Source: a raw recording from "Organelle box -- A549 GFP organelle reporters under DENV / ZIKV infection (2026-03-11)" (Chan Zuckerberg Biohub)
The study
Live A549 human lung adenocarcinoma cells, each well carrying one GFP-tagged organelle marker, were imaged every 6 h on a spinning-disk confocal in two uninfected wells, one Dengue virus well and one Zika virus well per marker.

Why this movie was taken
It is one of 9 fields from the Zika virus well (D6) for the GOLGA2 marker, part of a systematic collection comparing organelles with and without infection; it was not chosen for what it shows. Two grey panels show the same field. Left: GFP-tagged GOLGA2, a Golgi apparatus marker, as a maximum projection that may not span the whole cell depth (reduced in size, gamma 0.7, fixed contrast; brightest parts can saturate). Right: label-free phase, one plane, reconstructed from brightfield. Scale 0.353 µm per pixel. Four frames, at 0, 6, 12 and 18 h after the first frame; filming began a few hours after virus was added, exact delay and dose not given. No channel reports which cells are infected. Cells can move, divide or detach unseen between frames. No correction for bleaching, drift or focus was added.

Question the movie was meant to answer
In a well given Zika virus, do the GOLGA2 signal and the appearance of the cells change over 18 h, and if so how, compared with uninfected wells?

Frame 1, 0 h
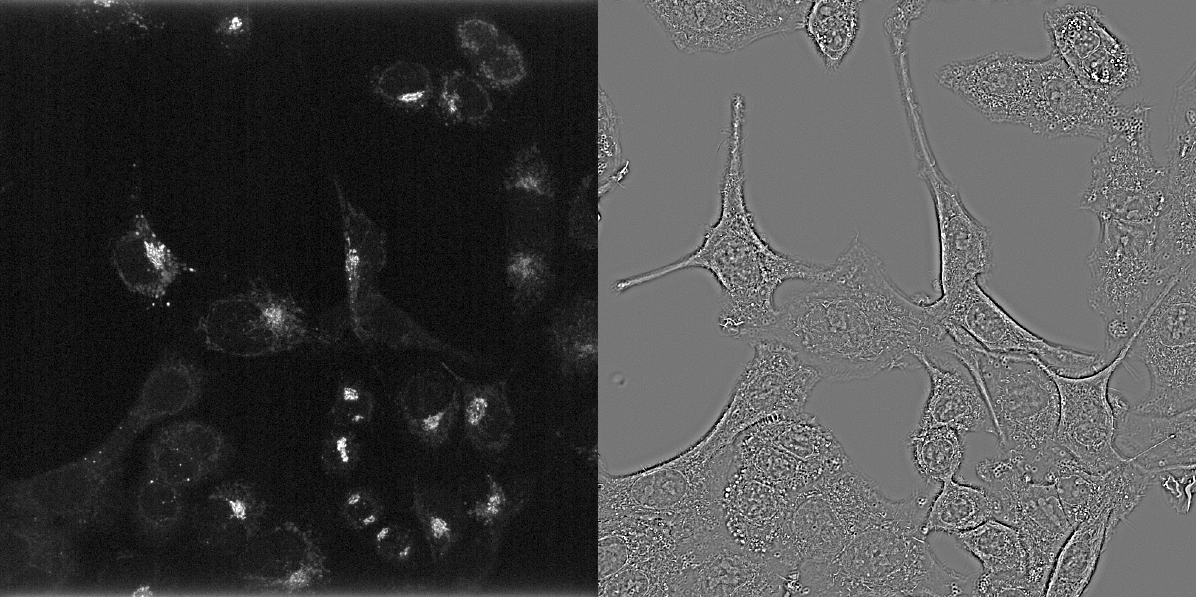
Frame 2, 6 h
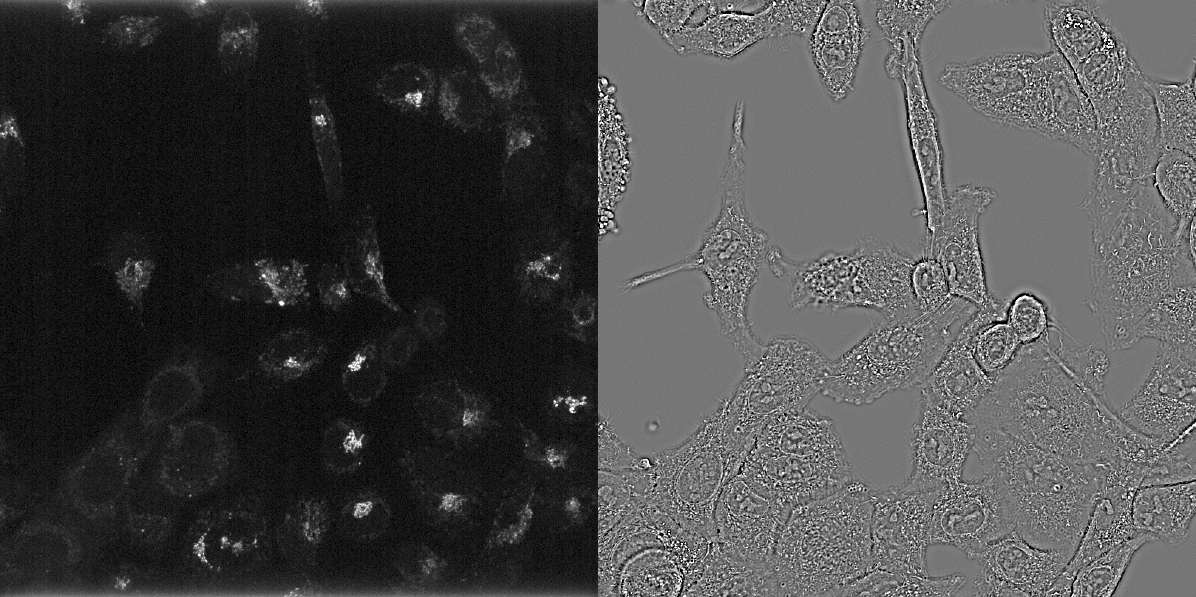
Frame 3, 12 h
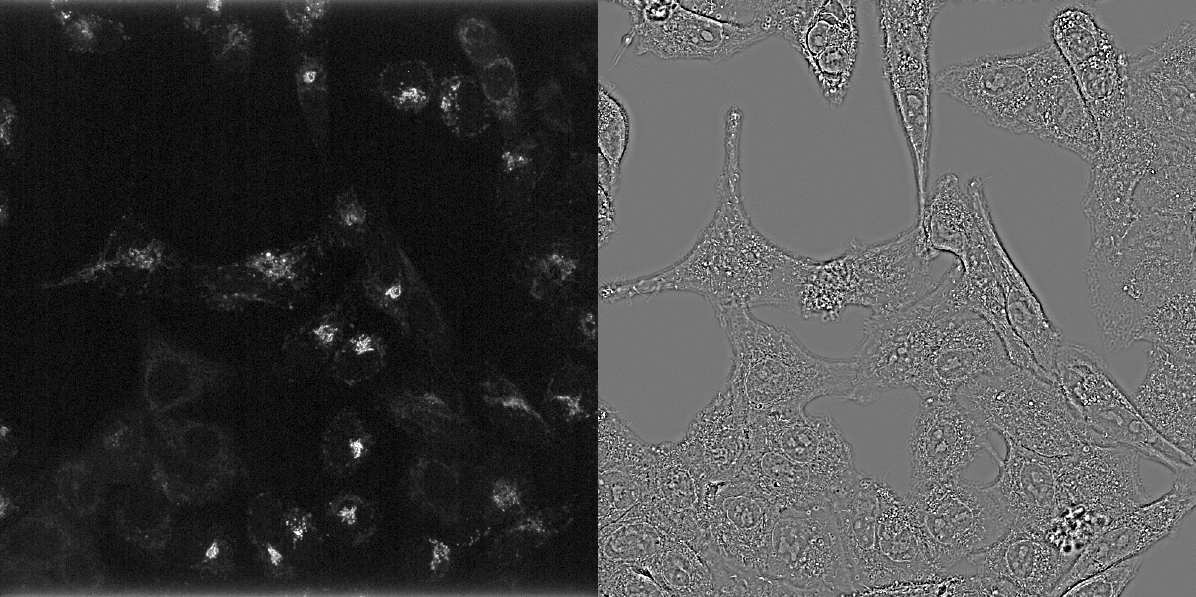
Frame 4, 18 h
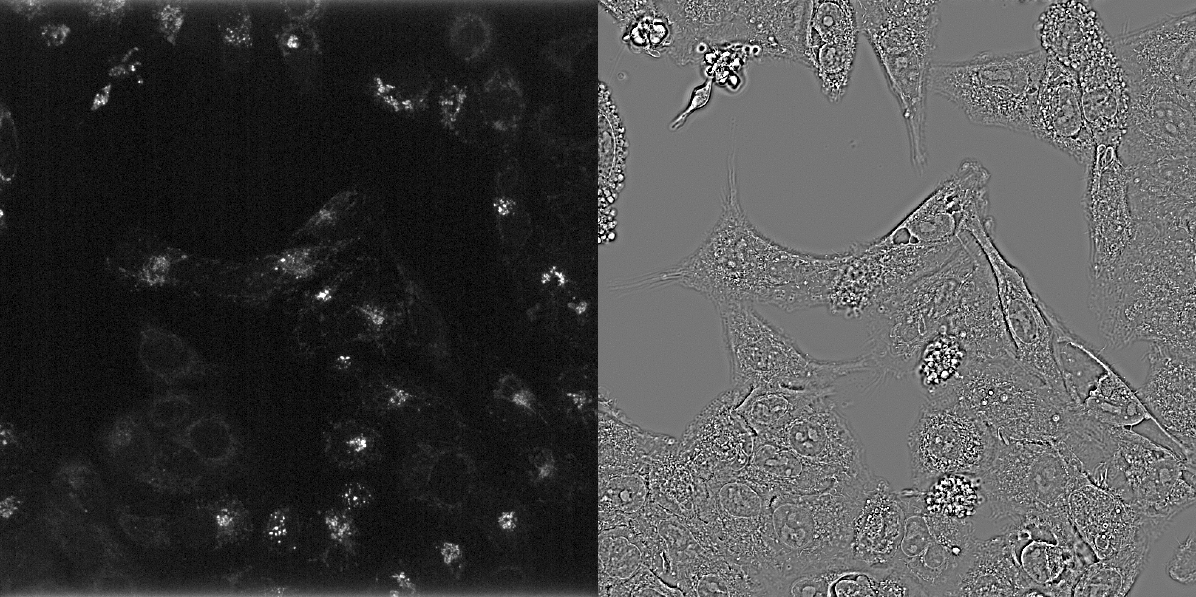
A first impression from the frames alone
Cells may go from a compact Golgi to a vesicle-packed body with GOLGA2 dots within one 6 h interval. At 12 h, cells at or next to both sites hold compact, reticular GOLGA2 and look flat in phase. At 18 h, each site holds a contracted, vesicle-filled body with only scattered GOLGA2 dots. If these are the same cells, ribbon loss and vacuolation happened together and fast, with no long loosening stage. Zika has been reported to cause a vacuolating, paraptosis-like death in other cells. Apoptosis or division with blebbing are alternatives. That these are the same cells is inferred from position, and neighbouring Golgi at 18 h could belong to the 12 h cells instead.

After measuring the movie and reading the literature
Dying cells with little Golgi signal left
Two shrunken, bubbling, probably dying cells appeared in a Zika virus well where flat cells with compact Golgi stood six hours earlier, but a position check shows that the cells cannot be matched reliably between frames, so how fast each Golgi broke up is not known.

What cannot be shown comes first. The claim needs cell identity between frames, a death-type reporter, an infection reporter and finer time steps. None exists in these data. Identity by position could be tested and came out badly: in this movie 6 of 7 compact Golgi at 12 h have no compact Golgi within 10.6 µm at 18 h, and in uninfected fields 25 of 75 also lose theirs from one frame to the next.

What is seen: between 12 and 18 h two contracted bodies packed with refractile spheres appear where flat cells with compact GOLGA2 stood. GOLGA2 in the lower one is in ten pieces, none above 31% of the area; the upper one keeps a small central cluster holding 78%. Their totals are 64 and 42, against 106-131 for seven Golgi nearby at 12 h. So the dotted pattern is true of 1 of 2 bodies and the signal loss of both. The maximum projection may not span a raised cell and may exaggerate the loss; it cannot produce the phase bodies. Six-hour sampling may create the impression of suddenness.

In all, I listed 16 body sightings in four virus movies and none in two uninfected movies. A compact Golgi lay within 10.6 µm one frame earlier in 6 of 16, and became scattered dots in 3, of which one at the frame edge is doubtful. The clearest is in ZIKV_0: from 99% in one piece to twelve pieces. Six had no Golgi peak nearby beforehand and one was already loosened. One body site still held a compact Golgi, probably a neighbour's.

The best reading is ordinary death, probably apoptosis-like. Of six sightings with a later frame none was seen to respread. Zika-infected A549 cells are known to shrink and bleb (PMC7349056), although wild-type cells there survived for days at low dose. Vacuolating, paraptosis-like death is the main rival and is not excluded. Infection as cause is untested; the Dengue field holds similar bodies, so nothing here is specific to Zika.

'No long loosening stage' should be dropped. One neighbour has a broken Golgi at 12 h, and at 18 h an uncontracted granular cell has a dotted Golgi, while another granular cell keeps a compact one.

GM130 dispersal by Dengue and Zika is published for other cells (PMC8648732). What is left is a weakly linked live example of Golgi loss at death. Imaging every few minutes with nuclear, caspase-3/7 and infection reporters would decide it.

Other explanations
1. Zika vacuolating, paraptosis-like death: about 20%. For: granular cytoplasm in uncontracted neighbours at 18 h; reported in neural progenitors and myoblasts. Against: no large clear vacuoles in the presumed precursors at 12 h, spheres beyond the outline, same bodies in the Dengue field, and paraptosis described as slower than apoptosis. Not excluded.
2. Mitosis with blebbing: about 3%. Against: cells that look mitotic here are smooth rings; 0 of 6 followed sightings respread.
3. Body moved in from elsewhere: about 7% each. For: bodies in ZIKV_0 and DENV_2 shift between frames, and 6 of 16 sightings have no Golgi peak nearby one frame earlier, though some cells carry dim marker. Against: balanced local tally, tail on the lower body.
4. Wrong precursor, for example a cell whose Golgi had already loosened: about 40% for the lower body, 25% for the upper. For: the position check and the fragmented neighbour at 12 h. This would remove the claim of a fast change.
5. Optical or projection effect on the signal: likely contributes in part. A raised, scattering cell may lie partly outside the projected depth. It would lower the total and could hide dim ribbon between bright spots; it would not create the phase bodies.

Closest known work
PMC7349056 (opened), nearest: Zika in A549; shrinkage and blebbing at 4 days, PARP cleavage and caspase-3/7 activity. Same virus, cell line and death shape; no Golgi marker.
PMC8648732 (opened): Dengue and Zika disperse or expand GM130 (GOLGA2) in BHK-21, Vero E6 and mosquito cells. Same protein and viruses; not tied to the moment of death.
PMC9555206 (opened): Zika vacuoles and paraptosis in neural progenitors; also summarises Monel 2017 (PMC5470047, tried, unavailable). No Golgi result in the passages read.
PMC7508361 (opened): caspase-independent vacuolating death in Zika-infected myoblasts. No Golgi result in the passages read.
PMC6992570 (abstract only): HSV-1, GM130 and apoptosis. Other virus.
PMC2199264 (from memory, GRASP65 cleavage in apoptosis; unavailable).
Left as new: only a live view of GOLGA2 before and after body formation in virus-exposed A549, without reliable cell identity.

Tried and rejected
Sham position check: compact Golgi with no compact Golgi within 30 px next frame: 21 of 30 in main, 15 of 41 in ZIKV_5, 29 of 55 in ZIKV_0, 16 of 27 in DENV_2, 25 of 75 uninfected. This went against linking cells by position. In the same check a scattered Golgi within 30 px next frame was found for 4 of 126 in Zika, 0 of 27 in Dengue and 0 of 75 uninfected, but it scored 0 of 7 in the main movie at 12-18 h and so missed the lower body that is visible; I therefore do not use it as a negative or as an infection effect.
Phase-texture detector: 53 hits, most not bodies, including 6 in uninfected fields that I judged to be granular cells, vacuoles or edges; it listed candidates, and the final call was by eye and unblinded. A looser threshold was useless. Field-wide count of scattered Golgi at 18 h: 5, 2, 4 in Zika, 1 in Dengue, 2 and 0 uninfected; uninfected is not zero, so not used. Registration for drift failed. ZIKV_5 (391,175) still has a compact Golgi at the body site (one piece, 100%), most likely a neighbour's, but it counts against the pattern. Folders other8 and other10 were already in the sandbox but not among my five opened movies, so they were not used.

